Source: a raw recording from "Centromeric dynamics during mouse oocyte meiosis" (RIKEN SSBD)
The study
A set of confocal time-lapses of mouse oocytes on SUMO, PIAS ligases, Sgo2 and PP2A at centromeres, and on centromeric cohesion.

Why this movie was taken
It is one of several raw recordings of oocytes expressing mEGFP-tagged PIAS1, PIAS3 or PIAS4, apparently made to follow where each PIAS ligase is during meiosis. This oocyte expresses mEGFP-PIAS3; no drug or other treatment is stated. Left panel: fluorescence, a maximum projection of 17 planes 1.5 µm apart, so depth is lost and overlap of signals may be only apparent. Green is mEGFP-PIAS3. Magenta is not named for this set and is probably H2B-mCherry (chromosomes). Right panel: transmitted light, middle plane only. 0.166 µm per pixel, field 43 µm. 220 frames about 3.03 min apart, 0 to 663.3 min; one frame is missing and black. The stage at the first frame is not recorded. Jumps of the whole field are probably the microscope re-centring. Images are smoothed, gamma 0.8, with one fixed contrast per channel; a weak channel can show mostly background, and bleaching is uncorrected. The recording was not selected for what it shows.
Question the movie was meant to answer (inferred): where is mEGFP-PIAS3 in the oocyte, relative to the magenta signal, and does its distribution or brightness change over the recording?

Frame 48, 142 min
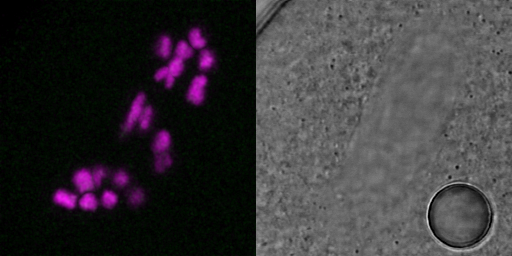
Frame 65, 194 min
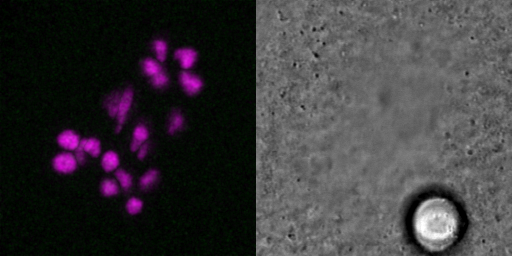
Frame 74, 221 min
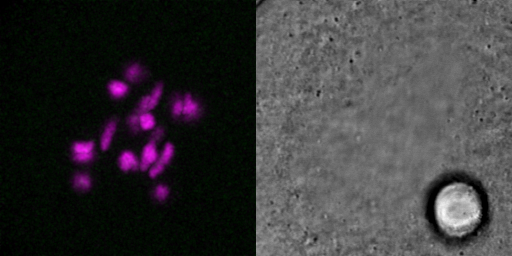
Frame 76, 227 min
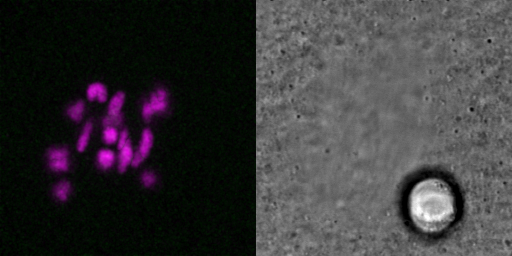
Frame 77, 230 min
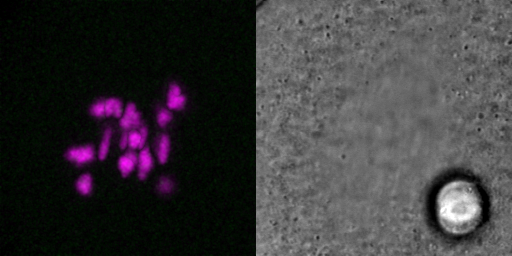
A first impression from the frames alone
Unaligned bivalents are carried to both ends of a very long early spindle, then brought back. Frames: about 17-20 compact bodies become drawn out along a lengthening organelle-poor zone by 112-130 min. They form two end groups with a few between, reach a spread of about 38 µm by 161 min, and are back under 30 µm by 194 min. At 130 min the end groups lie close to the ends of the zone, so many chromosomes sit near the poles. Established: mouse oocytes usually first gather bivalents into a prometaphase belt around a ball-like spindle, and bipolar elongation takes hours. Inference: bipolar elongation came early, or the polar ejection force/belt-forming step (chromokinesins, kinetochore-organised antiparallel microtubules) was weak, so poles dragged chromosomes outward. This anaphase-like scatter without separation is the most unusual dynamic in the movie and may underlie the later misalignment. PIAS3 overexpression is only one possible cause.

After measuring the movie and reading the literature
Egg chromosomes scatter along overlong spindle, then regather
In one of five maturing mouse egg cells examined, chromosome pairs spread almost end to end along an unusually long clear zone, probably the spindle, and then gathered back to the middle; the cause is untested, and the same sequence is already published for eggs given too much of the motor HSET.

Tests that are missing or went against the claim come first. Microtubules and poles are unlabelled, z-planes are not available, and no oocyte lacks a PIAS fusion. The other PIAS3 oocyte that matured does not show the event. Cause is therefore untested.

Seen, in 1 of 5 maturing oocytes. The nuclear envelope breaks down at about 60 min. Instead of staying in a compact group, the chromosomes are drawn out along a lengthening organelle-poor zone. Their projected spread rises from 18.8 µm at 88 min to 39.7 µm at 161 min and returns to 29 µm at 194 min and about 19 µm at 300 min. The zone, measured in transmitted light, reaches 41.9 µm at 142 min, then becomes shorter and wider. Up to 20 bodies are counted, so these are bivalents and not separated homologs. At 155 min, 12-14 of 20 lie more than 8 µm from the centre, in two end groups. Central bodies are elongated along the axis; end bodies are rounder and unaligned. The first reader's description is confirmed.

Could the projection have made it? Not the spread itself: a projection can shorten a length but not lengthen it. Tilt could exaggerate the return. Against tilt as the only cause, the spread shrank more than the zone and the set widened, but the zone is seen in one plane. Six threshold settings agree and the chromosomes never touch the field edge. The zone does touch the edge in three frames, and at 161-179 min about 30% of chromosome pixels lie outside it.

With the same measure, the other oocytes reach 23.9 (PIAS3 L4), 23.8 (PIAS4 L8), 26.6 (PIAS1 L11) and 28.7 µm (PIAS1 L14, incomplete and cropped). L11 shows a mild two-ended arrangement and the L8 zone lengthens briefly to 30 µm, so this may be the extreme of a range. PIAS3 L6 never broke down its nucleus.

Inferred. Early bipolar elongation that bypasses the belt, followed by shortening and congression, fits best. A weak polar ejection force is less likely, since the zone itself was long and early. Failed Prc1 recruitment predicts late bipolarization.

The phenotype is in print. With HSET overexpression, mouse oocyte spindles are bipolar 1.5 h after breakdown, average 36 µm, have chromosomes scattered from pole to pole, and shorten to control length by 7 h, with some chromosomes left unaligned. What remains new is one occurrence without deliberate HSET excess. The source paper was not found; the record does not mention it.

A PIAS3 effect is unlikely on present evidence (about 8%). Tubulin imaging with graded PIAS3, ligase-dead PIAS3 and mEGFP alone would decide.

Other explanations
(1) Root cause is oocyte-to-oocyte variation or injection/handling, same mechanics: about 55%. For: one oocyte; L11 shows a mild form and the L8 zone also lengthens transiently (24.7 to 30.0, then about 25 µm); polar chromosomes occur occasionally in unmanipulated oocytes. Against: 39.7 µm against 23.8-28.7 µm in the other four. (2) Root cause is PIAS3 excess changing a SUMO target: about 10%. Against: L4 makes a belt, though PIAS3 dose cannot be compared because contrast is set per movie. (3) Weak polar ejection force or belt-forming step with normal elongation timing: about 10%. Against: the zone itself is long and early, and most bivalents later congress. Not tested directly. (4) Failed kinetochore Prc1 recruitment: under 5%; its loss delays or blocks bipolarization. (5) Projection, tilt, re-centring, edge or display artefact producing the whole event: about 4%. (6) Anaphase-like homolog separation: under 3%. The rest is other, unspecified causes.

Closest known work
Nearest: PMC5797964 (opened in part; HSET overexpression in mouse oocytes, EMBO Rep 2018). Same: spindle bipolar at 1.5 h after breakdown, mean 36 µm and up to 54 µm; chromosomes scattered from pole to pole in most oocytes; spindle shortens to control size by 7 h; 40% with unaligned chromosomes before anaphase; controls at 1.5 h are a ball of about 26 µm. Differs: excess HSET is the cause there, with labelled microtubules and replicates; here HSET is not manipulated, there is one oocyte, the spindle is inferred, and no anaphase occurs by 663 min (modest delay there). Left as new: only that it can occur without deliberate HSET excess, in an oocyte expressing mEGFP-PIAS3. PMC7253481 (opened by passages): Prc1 loss delays bipolarization, unlike here. PMC12457643 (opened by passages): KIF11 drives belt formation and elongation; reduced dose impairs elongation, the opposite. PMC5222697 (abstract only): worm PIAS needed for chromokinesin recruitment and congression; another organism, loss not excess. PMC12311101 (abstract only): Ccdc69 loss elongates MI spindles; early scatter not checked.

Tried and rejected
Threshold choice: no effect. Chromosome edge clipping: none. Duplicated frames: none in frames 35-76; the smallest frame-to-frame difference in the red channel is 5.88. Depth loss: summed red (thousands) is 597-686 at frames 40-55, 611-715 at 58-64, then 648, 613, 561, 537, 597 at frames 67-79; it does not fall until after the spread is nearly back, but a summed maximum projection is only a weak test and overlap also lowers it. Rigid tilt: spread shrinks more than the zone and the short axis grows from 11 to 18-19 µm, which argues against tilt as the sole cause; without z-planes it cannot be excluded as a contributor. Positive control: the same measure finds anaphase in L4 (15 to 38 µm) and L8 (15 to 31 µm). PIAS3 dose comparison: not possible. Zone measurement in L4 and early L11: unreliable or not made, a refractile body covers the zone. Correction to my first draft: the end groups at frame 52 are 7 and 7 (peaks) or 6 and 6 (segments), not 7 and 5.

